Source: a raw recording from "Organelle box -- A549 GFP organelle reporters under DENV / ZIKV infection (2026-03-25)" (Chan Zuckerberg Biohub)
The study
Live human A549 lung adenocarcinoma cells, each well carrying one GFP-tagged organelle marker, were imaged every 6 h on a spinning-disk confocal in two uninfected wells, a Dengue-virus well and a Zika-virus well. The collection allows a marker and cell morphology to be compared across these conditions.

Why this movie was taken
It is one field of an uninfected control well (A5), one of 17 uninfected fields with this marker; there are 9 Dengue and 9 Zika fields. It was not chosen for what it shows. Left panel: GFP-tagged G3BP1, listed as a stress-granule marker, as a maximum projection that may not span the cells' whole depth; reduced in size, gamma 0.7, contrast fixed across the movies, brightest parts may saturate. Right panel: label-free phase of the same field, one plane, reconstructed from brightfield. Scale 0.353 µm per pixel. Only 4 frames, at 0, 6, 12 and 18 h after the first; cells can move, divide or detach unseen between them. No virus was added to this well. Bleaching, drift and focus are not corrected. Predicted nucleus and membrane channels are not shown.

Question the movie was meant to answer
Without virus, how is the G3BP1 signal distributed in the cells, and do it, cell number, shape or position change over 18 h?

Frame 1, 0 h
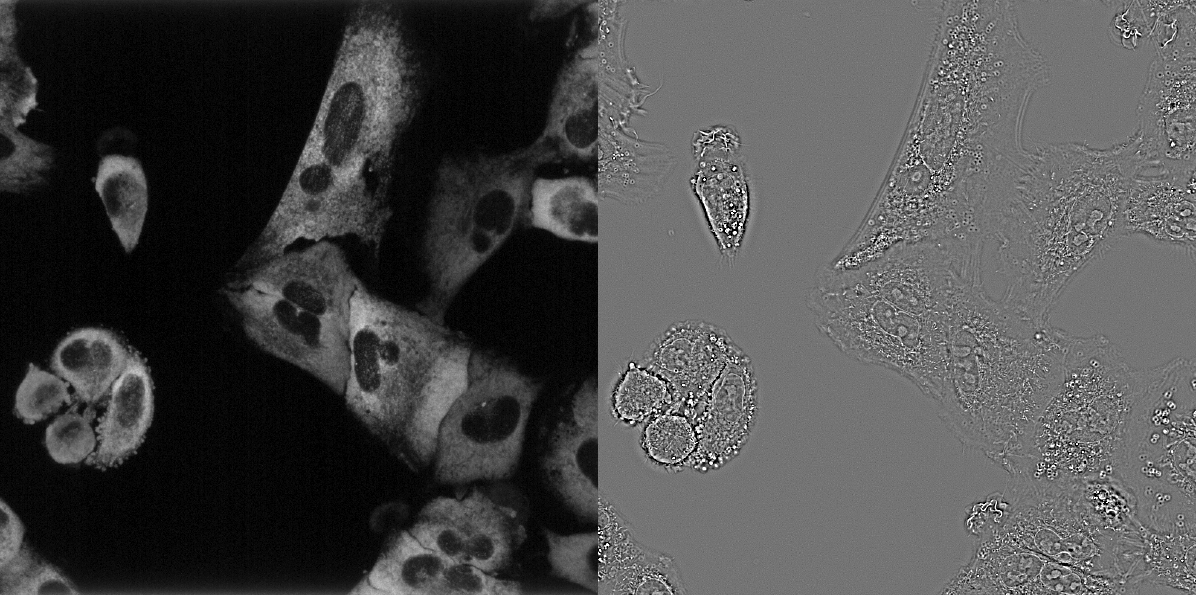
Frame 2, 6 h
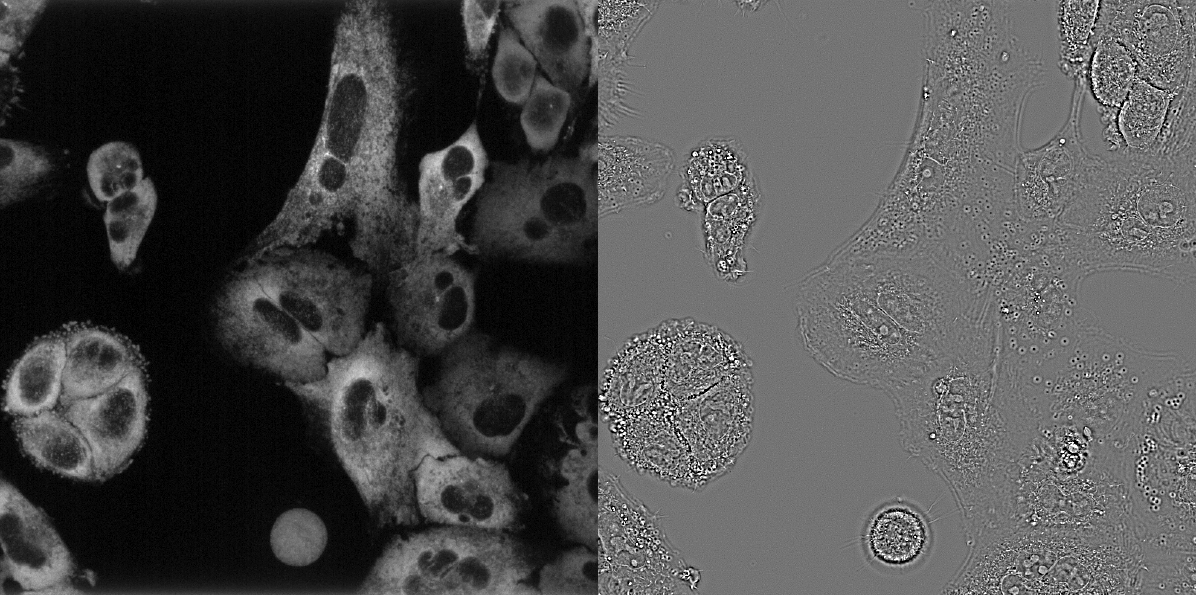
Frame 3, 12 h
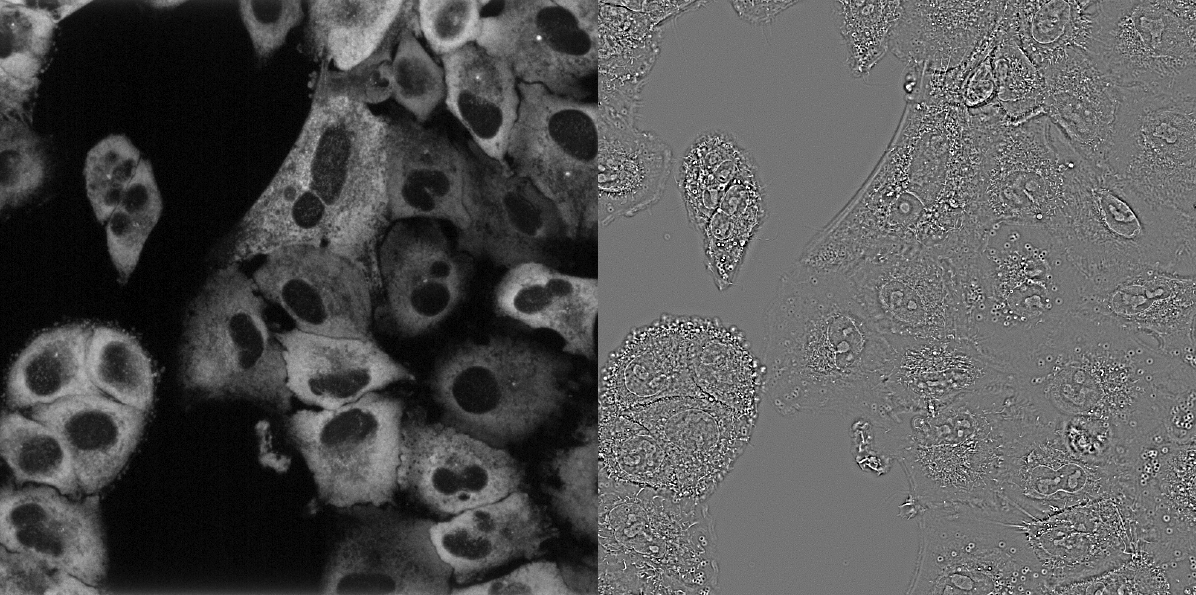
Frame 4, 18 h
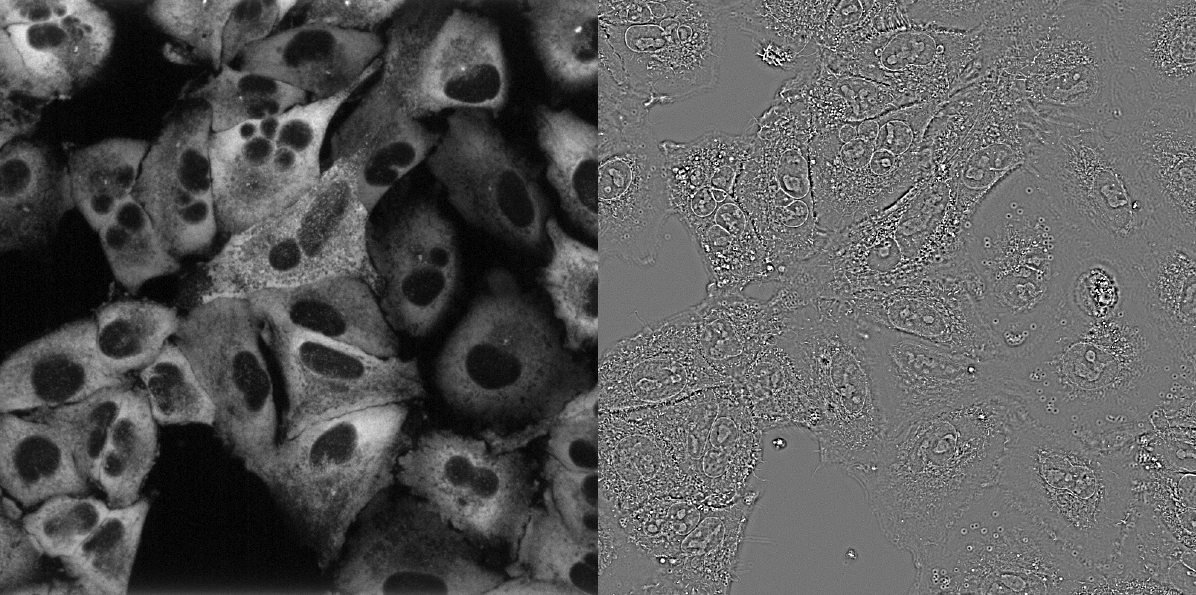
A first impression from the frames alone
A cell with a lobed nucleus and satellite may have divided into two cells with single, regular nuclei. The frames show a curved main nucleus with a small satellite at 0 h, and closely packed nuclear lobes with bright G3BP1 clefts at 6 h. At 12 h two adjacent, similarly bright cells occupy this place, each with one main nucleus and a G3BP1-dim zone on the side facing away from its neighbour. At 18 h both nuclei are smooth and single. Inference: this looks like a division between 6 and 12 h, with matched marker level and mirrored polarity as expected for sisters. If so, a misshapen nucleus was rebuilt into regular ones, the reverse of the persistence seen in the elongated and tapered cells. The notes do not describe this. Mitosis was not seen and one of the two cells could be an arrival.

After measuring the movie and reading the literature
Odd-shaped nucleus, then two cells with rounder nuclei
In one place in one film, a cultured human lung cancer cell with a misshapen nucleus was replaced within 6 hours by two cells with more regular nuclei; an unseen cell division is the likeliest reason, but nuclei in the same film also appear to become regular without any division.

What cannot be tested comes first. No frame lies between 6 and 12 h, and the predicted nucleus and membrane channels and z-stacks are not available. Division, parentage and any repair of nuclear shape are therefore inferred, from one sequence.

What is seen: G3BP1-GFP fills the cytosol and leaves nuclei dark. A cell in the central sheet has an elongated nucleus with a joined side lobe at 0 h (solidity 0.76-0.80) and folded lobes with bright clefts at 6 h. At 12 h two abutting cells, U and L, occupy its place, each with one main nucleus (solidity 0.90-0.92 and 0.92-0.94). At 18 h only one of the two nuclei is smooth; L's is notched (0.90-0.92). So the description is largely right, but its ending is not.

Did it divide? I estimate 60%. U and L lie between the lobed cell's former neighbours, their GFP-dim zones are mirrored and match granular bands in phase, and their nuclear areas are plausible for daughters. Combined footprint is only roughly conserved: 1642-1915 um2, depending on how it is outlined, against 1849 um2. Similar GFP is uninformative because other cells match. Two rivals remain at about 20% each. A mitotic round cell 39 um away at 6 h has no identified daughters and could be the parent. Or one cell is the lobed cell reshaped, beside an arrival.

Did division restore the nucleus? The control speaks against needing it. An isolated colony in the same movie holds four cells at 0, 6 and 12 h; one has a lobed nucleus at 0 and 6 h, yet all four are regular at 12 h. Identity between frames is inferred, but the count is unchanged. A maximum projection could also make a folded nucleus look lobed and a flattened one smooth.

Repeats: none in four other movies, where not every cell was tracked. The one lineage with clearly lobed mothers gave one regular daughter of four; one more was regular apart from a satellite, and two were lobed or in pieces. Other apparent divisions yielded mostly, not only, irregular nuclei, too few for a rate.

The record reports nothing on this. The nearest paper opened, PMC2851613, filmed micronucleated HeLa cells giving two apparently normal daughters or, more often, daughters with more micronuclei. PMC13761373 reports nuclear blebs both reaching mitosis and being reabsorbed in interphase. What is left is another cell line and one unseen event: ordinary and of low interest.

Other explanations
1) U and L are daughters of the round mitotic cell at (300,537) at 6 h (no nucleus, retraction fibres), and the lobed cell left. FOR: its daughters are not identified; a cell at (470,540) at 12 h has a curved nucleus with a satellite. AGAINST: the lobed cell would have to travel about 60 um around a nearly still neighbour; the bottom group at 6 h explains that cell better (by eye). About 20%.
2) One of U/L is the lobed cell reshaped without dividing, the other an arrival. FOR: interphase reshaping in the left colony and, by eye, in the lower nucleus of the neighbouring pair (its 0, 6 and 18 h masks merged or clipped). AGAINST: the footprint would drop from about 1850 to 570-1215 um2; mirrored polarity. About 20%.
3) Projection: the GFP panel is a maximum projection, so a folded or tilted nucleus can look lobed and a flattened one smooth; cytoplasm above a nucleus can create clefts. This could produce the shape change, not the second cell. Not testable here.
4) Frame selection: the files hold every recorded frame, but 6 h spacing could hide division, arrival or departure.
5) Saturation, splicing or drift: not supported.

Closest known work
- PMC2851613 (passages opened; figures not seen): nearest. HeLa H2B-GFP time-lapse; micronucleated mothers gave two apparently normal daughters (text on Fig. 7A) or, more often, daughters with additional micronuclei; budded cells were followed too. SAME: abnormal mother nucleus, regular daughters. DIFFERS: HeLa, hydroxyurea, histone label, 10-20 min intervals, mitosis seen. Left as new: only the cell line and the untreated culture, for one unseen event.
- PMC7502055 (passages opened): HeLa H2B-GFP, etoposide and untreated micronucleated controls; a minority of micronuclei reincorporate at mitosis, most persist. DIFFERS: micronuclei, not lobes.
- PMC13761373 (passages opened): MEF nuclear blebs, split about 50/50 between reaching mitosis and reabsorption in interphase; supports both division and interphase rivals. It cites bleb loss at mitosis in colorectal adenocarcinoma cells (Mouelhi, eLife 2024), which I searched for and did not find. DIFFERS: small blebs, other cells.
- PMC9968706 (abstract only): micronuclei mostly persist or reincorporate.

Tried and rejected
- Brightness matching: many cells match and the disc measure overlapped U and L.
- Footprint agreement 'within 4%': outline-dependent, withdrawn.
- 'Most divisions go the opposite way': narrowed. Other sequences read as divisions (inferred from frames) gave: main isolated cell, 2 of 2 fragmented; ZIKV_7, at least 1 of 2 strongly lobed, infected well; main left colony 12-18 h, one round nucleus followed by two segmented; against these, a small rounded pair at 0 h in the same colony gives regular nuclei by 6-12 h, mother unseen. Too few and unblinded for a rate.
- Masks: failed, leaked or merged in several cases. A check repeats them with one rule, three thresholds and outlines shown; neighbour pair, uninfected2_1 NE daughter and left-colony top cell at 0 h still merge or clip and are judged by eye.
- Phase specks as a midbody: specks already present at 6 h.

